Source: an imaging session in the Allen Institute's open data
# The neuron that fired when the spout was taken away

In this session one neuron in a mouse's motor cortex was wired to a water spout. Each trial began by pulling the spout out of reach, and the neuron's activity drove it back. It happened that this neuron fired when the spout was pulled away. Its response began in roughly 50 milliseconds, before the tone that announced the trial. The event that set the problem therefore also supplied part of the answer.

That response hardly changed over some 300 trials. Performance did change, first slowing by more than a factor of two and then becoming very fast, but both swings trace to the apparatus. In between, a threshold set too low stalled the task for about six minutes in all. Those waits show what the neuron does when nothing is happening: it keeps bursting, often just as the mouse starts to lick the dry spout, and several neighbours respond to what follows a burst far more than to the burst itself.

## The circuit and the task

The upper layers of motor cortex combine input from sensory cortex, thalamus and other frontal areas, and pass their output to the deep layers that reach the brainstem and spinal cord. Their cells are known to respond to touch and to the outcome of actions as well as to movement. A brain–computer interface makes one of these cells, the conditioned neuron, the sole cause of reward. In a study of this task, mice raised that neuron's activity within tens of trials while most surrounding cells changed little (Daie and colleagues, 2026, bioRxiv preprint). Those experimenters deliberately chose neurons with weak responses at the start of a trial, so that there would be something to learn. The present session shows what can happen when the chosen cell has a strong one.

The mouse was a four-month-old female whose earlier training is not documented. Nineteen hand-picked cells, 125 micrometres deep in primary motor cortex, were imaged 19 times a second. They carried the red calcium indicator jRGECO1a under the Thy1 promoter and were most likely pyramidal neurons of upper layer 2/3. The mouse was also bred to give genetic access to noradrenaline neurons, but nothing here is a measurement of noradrenaline. Activity is given as a percentage of each cell's resting fluorescence. A "burst" is a transient reaching at least 40% above rest, presumably several spikes.

On each trial the spout withdrew 7 millimetres, and a tone sounded 0.18 seconds after it started to move. Whenever the conditioned neuron was brighter than a threshold the spout stepped forward, faster for brighter signals. If it came back within 10 seconds, a lick released water. The next trial could begin only after the neuron had stayed below threshold for half a second.

The threshold took three values. In the **strict block** of 133 trials it averaged 41% above rest, and the spout came back on 129 trials, including the first ten. During the **stalls** it lay slightly below rest, so the required half second of quiet came only by luck. Five of the eight trials run at that setting were followed by waits of 57 seconds or more. In the **lenient block** of 161 trials the threshold was 13% above rest, and the spout came back every time. Top speed needed only 65% above rest, down from 120%.

## The neuron answers the withdrawal of the spout

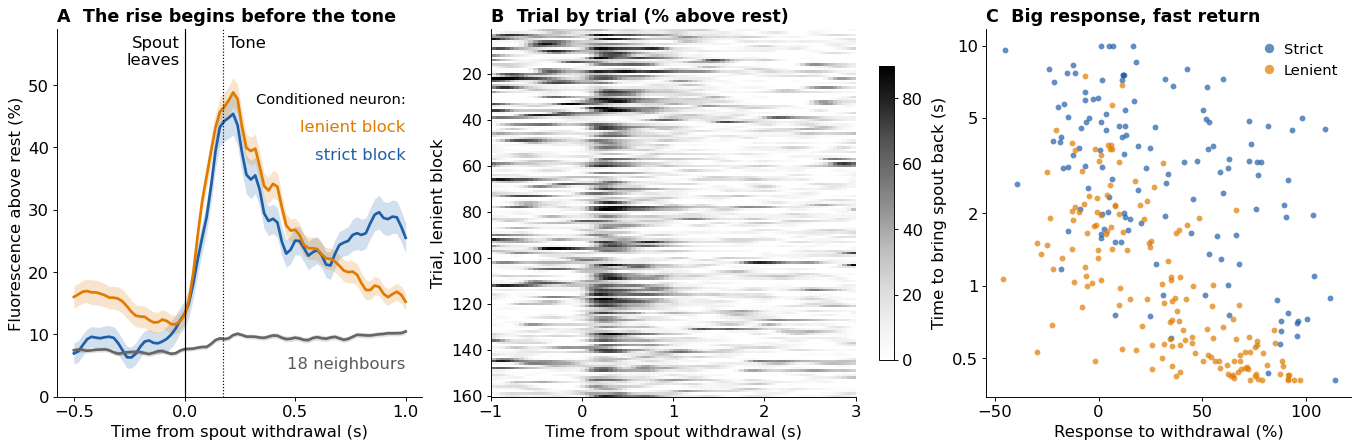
The conditioned neuron began to brighten about 0.05 seconds after the spout was sent away and peaked at about 0.2 seconds. The rise was well under way when the tone sounded (panel A). Imaging and behaviour are aligned to within about a tenth of a second, so the exact latency is uncertain, but the rise starts too early for the tone to be its trigger.

The response averaged 31% in the strict block and 31% again in the lenient block. It was unreliable from trial to trial (panel B), exceeding 20% on 55% of trials, against 12–15% of randomly chosen moments. Under the lenient rule, whether it came largely settled the trial (panel C). The spout was back a median of 0.57 seconds after the tone when the neuron gave such a response, and 1.8 seconds when it did not. In the strict block the figures were 2.3 and 4.2 seconds, because there the first response was seldom enough and the neuron usually had to burst again.

The response did not depend on predicting the moment. In the lenient block it was 33% when the trial began on its usual schedule, about four seconds after the previous water, and 31% on 43 trials that began more than a second and a half late. Nor did it seem to depend on wanting the water. On nine trials, nearly all near the end, the mouse let the spout arrive and never licked, and the response was still 26%.

Seven neighbours also brightened at withdrawal and one dimmed, but over both blocks the largest neighbouring response was 10% and the median was 2%. That contrast argues against a jolt of the brain or a general glow from surrounding tissue. Brain displacement, sampled about once a second, predicted almost none of the conditioned neuron's variation.

The probable source is fast sensory input: the sound or vibration of the motor, or the spout moving past the whiskers. A quick startle or orienting movement would look the same, and this recording cannot separate the two.

## Performance swung with the apparatus

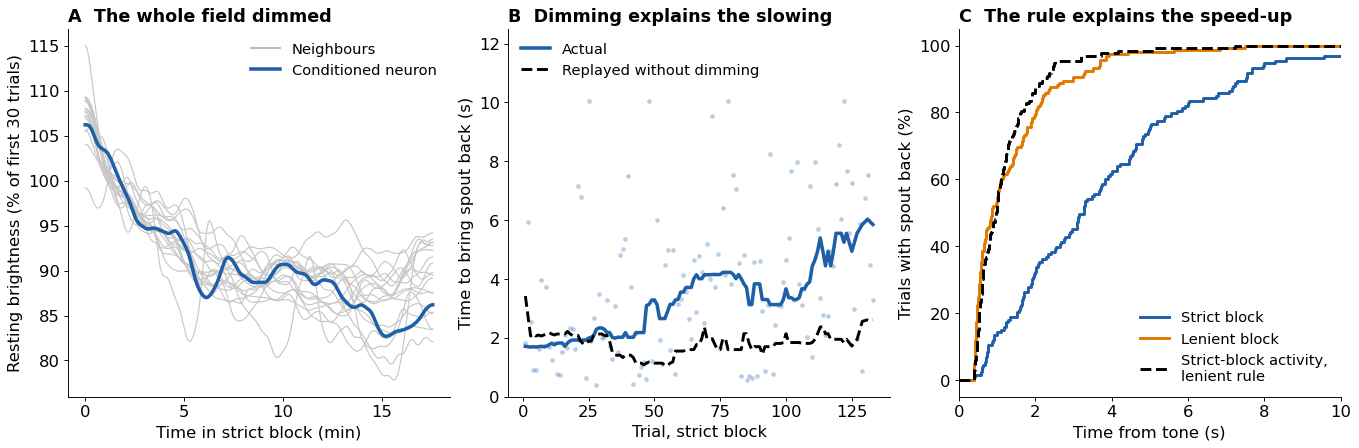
Over the strict block the median time to bring the spout back grew from 1.9 seconds in the first 30 trials to 4.7 seconds in the last 30. That looks like fatigue, but the neuron was not tiring. While the spout was away it produced 28, 25 and 28 bursts per minute in successive thirds of the block.

What fell was the brightness of the whole field. The conditioned neuron's resting fluorescence dropped by 15% and its neighbours' by 12% (panel A). Because the threshold was fixed in absolute brightness, it climbed in effect from 28% to 51% above rest. When the recorded activity is replayed through a model of the spout, with the neighbours' dimming taken out, the slowing disappears: 2.1 seconds early and 2.0 seconds late (panel B). With the dimming left in, the same model gives 1.8 and 4.5 seconds, close to what happened. Much of the lost brightness returned during a 90-second break, so permanent bleaching cannot be the whole cause.

The lenient block looks like mastery, with a median of 0.88 seconds against 3.3 in the strict block. Yet the strict block's activity, matched for resting brightness and replayed under the lenient rule, gives 0.99 seconds and nearly the same spread (panel C). The mouse gained little from the speed. The lower threshold also made the half second of quiet harder to achieve, delaying 72% of trials instead of 19%, and the median interval from one trial to the next shrank only from 7.5 to 6.4 seconds.

There is at most a hint of learning. The neuron's mean activity rose from 16% to 17% above rest across the strict block. Its withdrawal response went from 26% to 34%, a difference within trial-to-trial noise. Both are far from the roughly twofold growth reported by Daie and colleagues. A plausible reason is that 97% of trials already succeeded, which left little difference in outcome to drive plasticity.

Later the neuron grew quieter. Overall it burst 19 times per minute in the strict block, but 15, 12 and 10 times in successive thirds of the lenient block, perhaps because the rule asked less or thirst was fading.

## With no task, the neuron keeps bursting

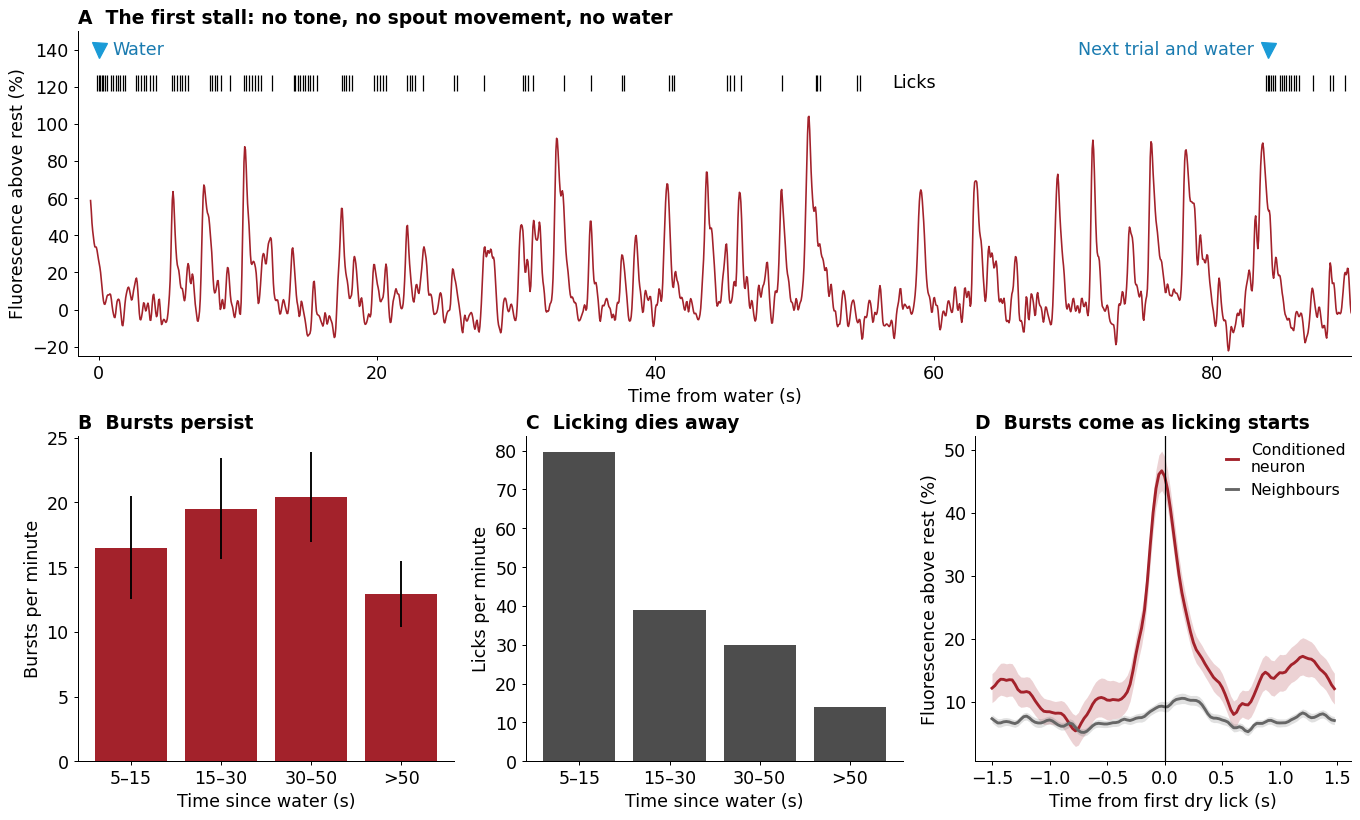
During the stalls the spout stood still within reach, no tone sounded and no water came. The conditioned neuron nonetheless produced 102 bursts in 358 seconds, or 17 per minute (panel A). They were irregular, and nearly as large as those that had moved the spout in the strict block: a median of 64% against 72%. A burst therefore needs neither a cue nor feedback from the moving spout.

The bursts also outlasted the mouse's licking. Between the early part of a stall and the period beyond 50 seconds, licking fell from 80 to 14 licks per minute, while bursts went from about 17 to 13 (panels B and C). Some of this persistence may be selection, since a stall ended if the neuron fell quiet. But the neuron also gave 12 bursts in the minute after the last trial of the day.

This background activity would have earned a good deal of water unaided. Replayed under the strict rule from arbitrary starting times, it brings the spout back within 10 seconds on 71% of attempts, with a median of 6.5 seconds. The real trials, replayed in the same way, give 95% and 3.3 seconds. The strict task mainly changed when an already busy cell fired. Its overall burst rate was close to that in the stalls, but rose to 27 per minute while the spout was away and fell after each reward.

The stalls came after 129 rewards, so they are not a naive baseline. The bursts may be the cell's ordinary habit, or they may be the mouse repeating something that had been paying off.

## Bursts often mark the start of licking

The stalls also reveal a link to movement that the task itself hides. In a normal trial activity must precede drinking, because it delivers the spout. In a stall there is no such constraint, yet bursts and licks still came together.

The mouse made 71 brief bouts of licking at the dry spout, typically about two licks each. The conditioned neuron rose by 33% around the first lick, reaching half its height about 0.15 seconds before the tongue made contact (panel D), too short a lead to show that it preceded the movement. A burst had just begun before 46% of bouts, compared with 16% of arbitrary moments. No shift of the lick times against the activity produced so close a match.

The cell is not a simple lick command, however. Of its 102 bursts in the stalls, 54 had no lick near them, and these were as large as the rest. It was also nearly silent during the long runs of licking that followed water.

One guess would unite the withdrawal response with these bursts. The neuron may belong to a circuit that starts a check on the spout, a movement of the whiskers, snout or jaw that only sometimes ends in a lick. The spout's sudden departure would provoke such a check, and so would a long wait. The video of the face was not available, so this remains untested.

## The bursts stop after a success

The clearest control over the neuron was negative. From 0.75 to 2 seconds after water, across 280 rewards, it burst only 3 times per minute. The task did not demand this, since the rule requiring quiet came into force only after that window.

Nor was the cell merely recovering from the burst that had won the reward. In the strict block, 83 bursts that did not bring water were followed by 49 further bursts in the period roughly one to two seconds later. The 95 bursts that did bring water were followed by only 3.

The pause did not need continued licking either. As the mouse drank its fill, licks per reward fell from 13 in the strict block to 5 over the last 40 rewards, and the run of licking shortened from 1.8 seconds to 0.5. In those last trials the tongue had almost always stopped by one second. The neuron still sat at only 5% above rest during the following second, against its average of 11% over that part of the session. But it was just as quiet on the nine trials whose water went uncollected, so the trigger could be the spout's return itself.

One neighbour did the opposite. It dipped as water arrived and then climbed by 12%, peaking about a second and a half later. It showed no such swing after 60 dry bouts of three or more licks, although those bouts were shorter than a real drink.

A completed trial thus appears to move these cells into a different state for a couple of seconds. Local inhibition is one candidate mechanism, since inhibitory neurons in mouse motor cortex are known to respond to reward (Lee and colleagues, 2022, eLife). It is equally possible that the mouse simply suspends the behaviour that drives the bursts.

## Neighbours follow the consequences of a burst

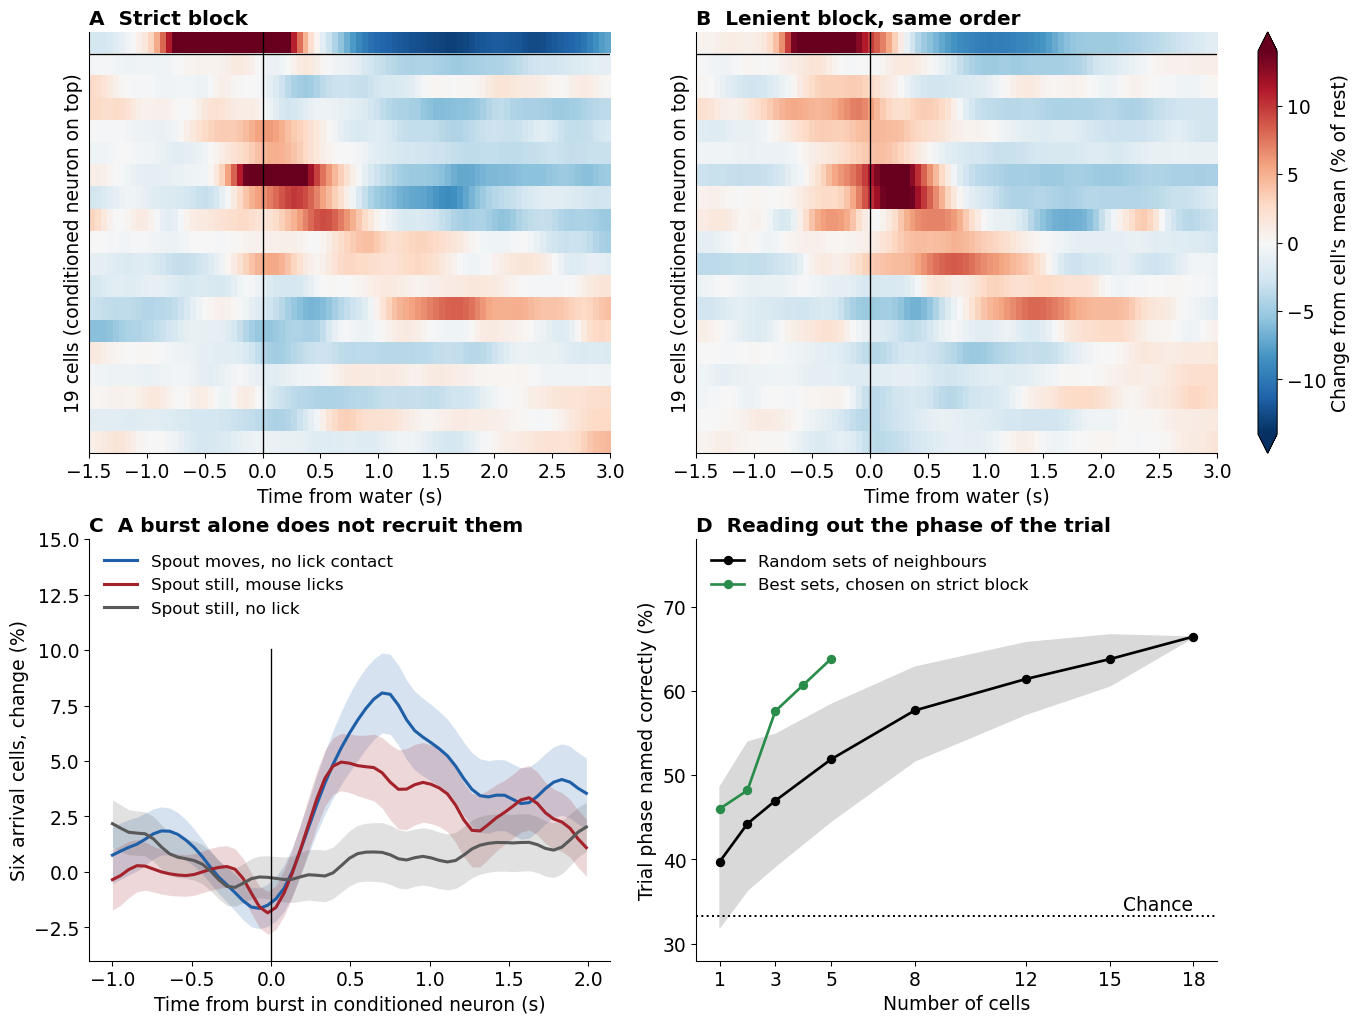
Around each reward the cells became active in a repeatable order (panels A and B). The conditioned neuron peaked 0.3 to 0.5 seconds before water, as the rule ensures. Six "arrival" cells, picked out in the lenient block, peaked within about 0.2 seconds of the water, and several others later. The order largely survived the change of rule. Four of the six also peaked near water in the strict block, and the median correlation between a cell's time course in the two blocks was 0.76.

It is tempting to read this as a chain, with the conditioned neuron exciting the next cells in line. The stalls argue against that (panel C). When a burst moved the spout in the strict block, the arrival cells rose by 6.6% even if the tongue touched nothing. When a burst in a stall was accompanied by licking, they rose by 4.5%. When a burst was followed by neither spout movement nor licking, they rose by 0.5%, indistinguishable from zero. The bursts themselves were the same size in all three cases, 63–64%. Idle bursts between and after lenient trials were likewise followed by only a 1–2% rise.

Much of the sequence therefore probably runs through the outside world. The neuron moves the spout, the mouse senses it and reaches with its tongue, and the other cells follow those events. This does not exclude weak direct connections, which these signals could miss.

Some structure did persist without the task. Pairs of cells were only weakly correlated, with a median near 0.05, but the pairs that went together during trials also did so in the stalls. The two patterns correlated at 0.73 for the strict block and 0.79 for the lenient one. Shared input could explain this, as could shared movements or stray fluorescence between nearby cells.

## Most cells carry a little of the task, mixed with movement

Fluorescence was locked to the time of water, beyond what time-shifted data produce, in 15 of the 19 cells in the strict block and 18 in the lenient block. These hand-picked cells need not represent the whole layer.

Each signal was small. Trial starts, spout steps, licks and water together predicted a median of 3% of a neighbour's moment-to-moment variation in held-out data, and 10% at best. The remainder includes much imaging noise, along with any movements that went unrecorded.

Pooling cells recovered a fair amount (panel D). A readout built from the strict block was asked to classify half-second samples from the lenient block as coming just before a trial, at the arrival of water, or about a second and a half afterwards. Chance is 33%. One random neighbour scored 40%, five scored 52% and all 18 scored 66%. The best five, chosen on the strict block alone, reached 64%. The arrival of water was the easiest moment to recognise, at 85%.

The average brightness of the neighbours scored only 40%, and removing it cost the full readout nothing, so a uniform wave of brightening does not account for it. Movement may account for a good part. The brain shifted by about a micrometre around rewards, and displacement predicted up to a fifth of an arrival cell's variation. Displacement alone scored as well as all 18 neighbours, and removing its share lowered their score to 51%. The strongest arrival cells gave clear calcium transients and probably fire when the mouse moves, but the weakest signals could be cells shifting in the image.

## What the session suggests

In this one mouse, a superficial motor cortex neuron had three properties that suited the task. It responded when the spout left, it burst repeatedly while the mouse was without water, and it paused after each success. Together these make a working controller, and the session gives little sign that any of them was built up that day. Whether they were native to the cell or left by earlier training is unknown. Skilled-looking control of an interface can arise from connecting a machine to a response that cortex already has.

